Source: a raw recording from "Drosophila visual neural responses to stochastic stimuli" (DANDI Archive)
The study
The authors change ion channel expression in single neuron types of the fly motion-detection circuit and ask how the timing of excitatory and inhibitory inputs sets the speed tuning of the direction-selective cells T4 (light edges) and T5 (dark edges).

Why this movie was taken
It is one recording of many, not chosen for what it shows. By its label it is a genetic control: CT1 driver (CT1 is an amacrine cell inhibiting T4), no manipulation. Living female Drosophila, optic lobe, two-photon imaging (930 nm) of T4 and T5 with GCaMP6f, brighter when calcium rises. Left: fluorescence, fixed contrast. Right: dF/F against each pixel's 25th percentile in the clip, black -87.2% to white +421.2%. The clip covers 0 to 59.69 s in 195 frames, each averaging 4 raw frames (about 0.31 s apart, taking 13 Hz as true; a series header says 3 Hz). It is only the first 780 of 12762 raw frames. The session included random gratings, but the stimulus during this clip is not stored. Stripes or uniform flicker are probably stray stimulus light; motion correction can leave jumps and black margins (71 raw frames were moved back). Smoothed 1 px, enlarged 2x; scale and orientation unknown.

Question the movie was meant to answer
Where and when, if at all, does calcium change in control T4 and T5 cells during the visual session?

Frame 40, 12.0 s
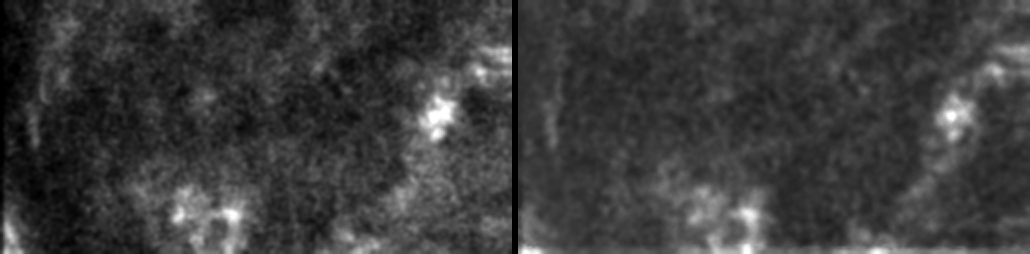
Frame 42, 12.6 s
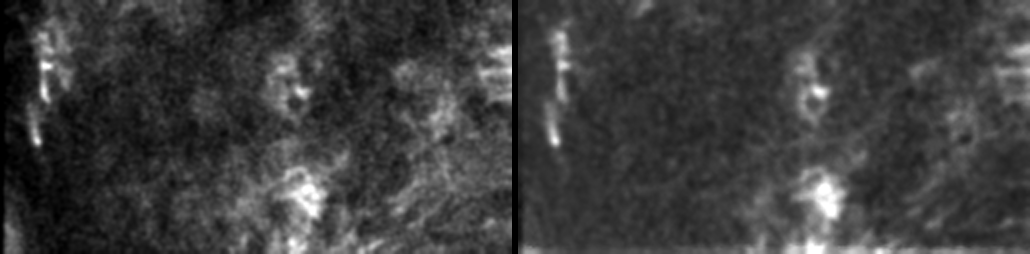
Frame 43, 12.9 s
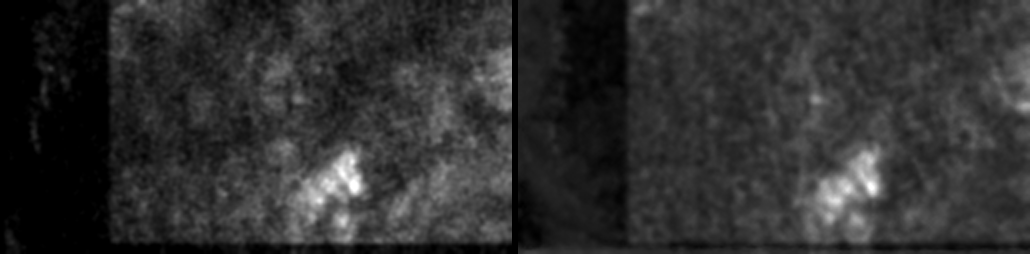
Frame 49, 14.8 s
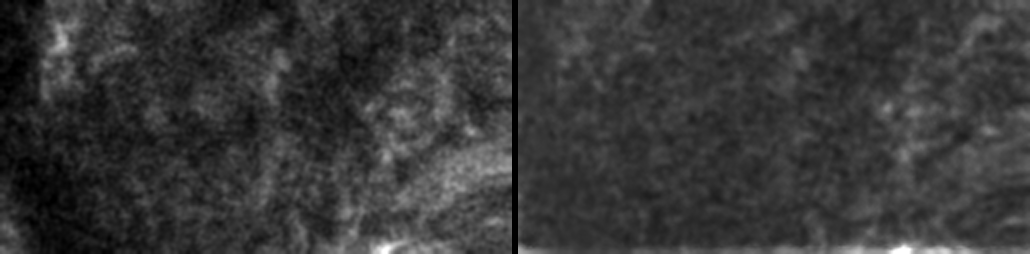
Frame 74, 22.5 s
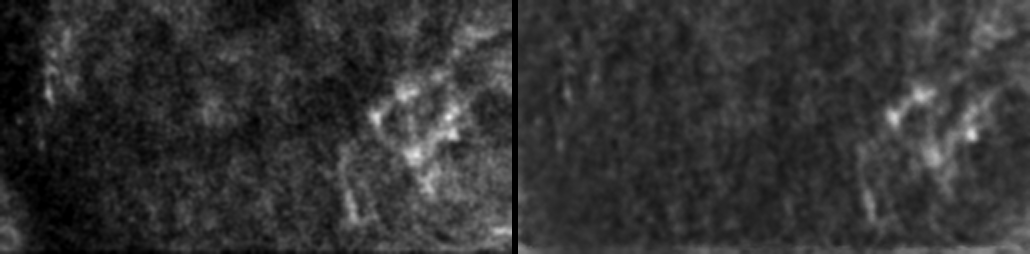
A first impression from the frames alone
Hidden half-cycle: wave, stationary activity, wave, then near silence, repeated about 24 s later. Seen: the first pair of waves (middles near 12.6 and 24.6 s) encloses stationary flicker (about 15-24 s) and is followed by near silence (about 27-33 s). The opposite-direction pair (near 34.6 and 46.8 s) also encloses stationary flicker (37-44 s) and is followed by fading activity and near silence (about 51-57 s). Silence follows the second wave of each pair, not the first, so the 48.6 s cycle seems to have two matching halves. Inference: the two waves of a pair may be opposite contrast edges. A light edge would leave a bright screen on which the fly's own movement or display flicker still drives T4/T5, and a dark edge would leave a dark, silent one. Alternatively, separate slots hold edges moving in other directions, only some of which suit cells in this plane.

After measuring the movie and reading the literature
Some fly motion cells quiet on dark screens
In this fly the motion-detecting cells show two waves of activity with scattered flickering between them and near silence after the second, probably because a bright edge lights the screen and a dark edge then switches it off; three of six flies show the whole pattern.

Three limits come first. No stimulus log exists, only one 48 s cycle is in the clip, and the whole pattern is found in three of six flies.

The first reader noticed that calcium in T4 and T5 cells comes in two pairs of travelling waves, with stationary flicker inside each pair and near silence after it. In the main movie that is there. Local events cover 0.40% and 0.88% of the field inside the pairs, against 0.01% before them, 0.07% after the first and 0.14% after the second; dark noise events are practically absent. The looser dF/F measure agrees (0.083 and 0.060 against 0.010, 0.024 and 0.022).

The wave times are not this fly's private rhythm: all six flies, of three genotypes, share them, and the last two waves run leftward in all. A fixed stimulus block therefore seems to open each session, in slots of about 12 s.

The reader guessed opposite contrast edges. The microscope itself seems to have recorded the screen. Background in places with little tissue is high between the waves of a pair and low outside: 19, 59, 23, 61, 19 raw units in one fly's empty corner. In the cleanest fly the step is nearly the same on dim and bright tissue, like added light and unlike calcium. I infer a light edge that leaves the screen bright, then a dark edge. This is clear in three flies, noisy in the main movie and 15982407, and contradicted by the chosen box in 15982809, where tissue moved or changed.

What happens on the bright screen is less uniform. Columns chosen in one bright window are again above average in the other in four of six flies; one is weak and one goes the other way. Two flies stay active after the second wave, and one is inactive in its second bright window. The cause is untested. The reader's fly movement is not favoured by a coarse measure of image shift, which is neither consistently larger on the bright screen nor consistently tied to events; eye movement and display flicker could not be measured. Slow decay fits one fly.

Starting a T4/T5 session with light and dark edges to pick cells is established practice elsewhere (PMC13211874), and the cells' edge preferences are known (PMC5582866). The source paper could not be opened. The cycle is thus mostly ordinary: an edge probe whose two halves share a luminance sequence. Left as mildly new is ongoing activity on a static bright screen, in some flies. A practical point also remains: stray light can help date the stimulus in files without a log, and a pixel-wise dF/F there mixes light with calcium.

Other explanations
1. Edges moving in directions this plane does not see fill the flicker and quiet slots (reader's alternative). Against: the leak plateaus there and activity sits at fixed sites. Vertical edges are not directly excluded. 0.07.
2. The pedestal is out-of-focus GCaMP signal. For: 15982809 and 15982407 vary with tissue. Against: tissue-free corner, near-uniform step in the cleanest flies. 0.15.
3. Dark edge first, then light. Against: sign of the pedestal. 0.05.
4. Driver of activity on the bright screen:
 (a) Fly or brain movement (reader's proposal). Tested coarsely: in-plane shift is not consistently larger in bright windows (main 2.63 and 1.26 px against 1.41, 0.63, 1.89; 15982917 0.63 and 0.80 against 0.57, 0.45, 1.24), and within bright windows movement and events correlate at -0.39 to 0.35 with mixed sign. Not favoured; eye movements were not measured, and the shift estimate is itself disturbed by activity.
 (b) Display flicker (reader's proposal). Untested.
 (c) Slow decay after the first wave. Fits 15983044, not columns that grow mid-slot in the main movie, 15982407 and 15982917 (by eye).
 (d) Luminance-dependent tonic drive. Untested.
5. Spontaneous or state-dependent activity. Against for the timing: shared by six flies. It may explain 15982407 and 15982367, which stay active after wave 2 (0.54% and 0.44%). 0.1 for the between-wave activity.
6. Photon noise added by stray light. Against: no negative events in bright windows beyond 0.05%. 0.02.

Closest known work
Nearest opened: PMC13211874 (passages). Its Methods say T4/T5 recordings always started with ON and OFF edges moving in four directions, used to pick T4 and T5 terminals; GCaMP6f. Same: cells, indicator, edge block at session start. Differs: 20 deg/s edges, another laboratory, nothing on activity between edges in the passages read. Left as new: only the ongoing activity on a static bright screen, full pattern in 3 of 6 flies.
PMC5582866 (passages): T4 prefers light and T5 dark edges, layers by direction. Differs: nothing on static screens in the passages read.
PMC8371135 (passages): Tm9, a T5 input, responds to full-field OFF flashes with sustained kinetics, i.e. the opposite sign to activity on a bright screen.
PMC10673857 (passages): T4/T5 with expanding discs; no match.
PMC6338461: word 'flicker' absent; not read further.
PMC5047565 (abstract opening only; not opened): response patterns of T4/T5 terminals to motion directions.
PMC5097865 could not be opened.

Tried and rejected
Separate neuropils for waves 1 and 2 (pure T4 against pure T5): same-direction wave maps overlap (main r 0.60 and 0.46; opposite directions 0.03-0.14), which fits a shared direction layer but does not prove contrast; in 15982367 and 15983044 waves 1 and 3 overlap too (0.40, 0.58). Temporal SD per state: weak, spoiled by margins. Peak-time fits for waves 1 and 2: contaminated by stationary activity. First event detector: unusable in 15982367 and in the last window of 15982407, replaced by a check. Spots in a check were chosen for the windows they illustrate, so only their behaviour in the other windows counts; a check does this without that bias.
Could processing have made it? Projection: none, a single plane. Averaging four raw frames hides fast flicker but cannot make 12 s slots. The 25th-percentile baseline affects levels, not timing, and a check uses the other panel. Fixed contrast clips very dark pixels, so the lowest pedestal values (19 raw units, near the 17.08 floor) may be overestimates. Excerpting leaves one cycle, so 'repeated' means two halves within a fly plus other flies.

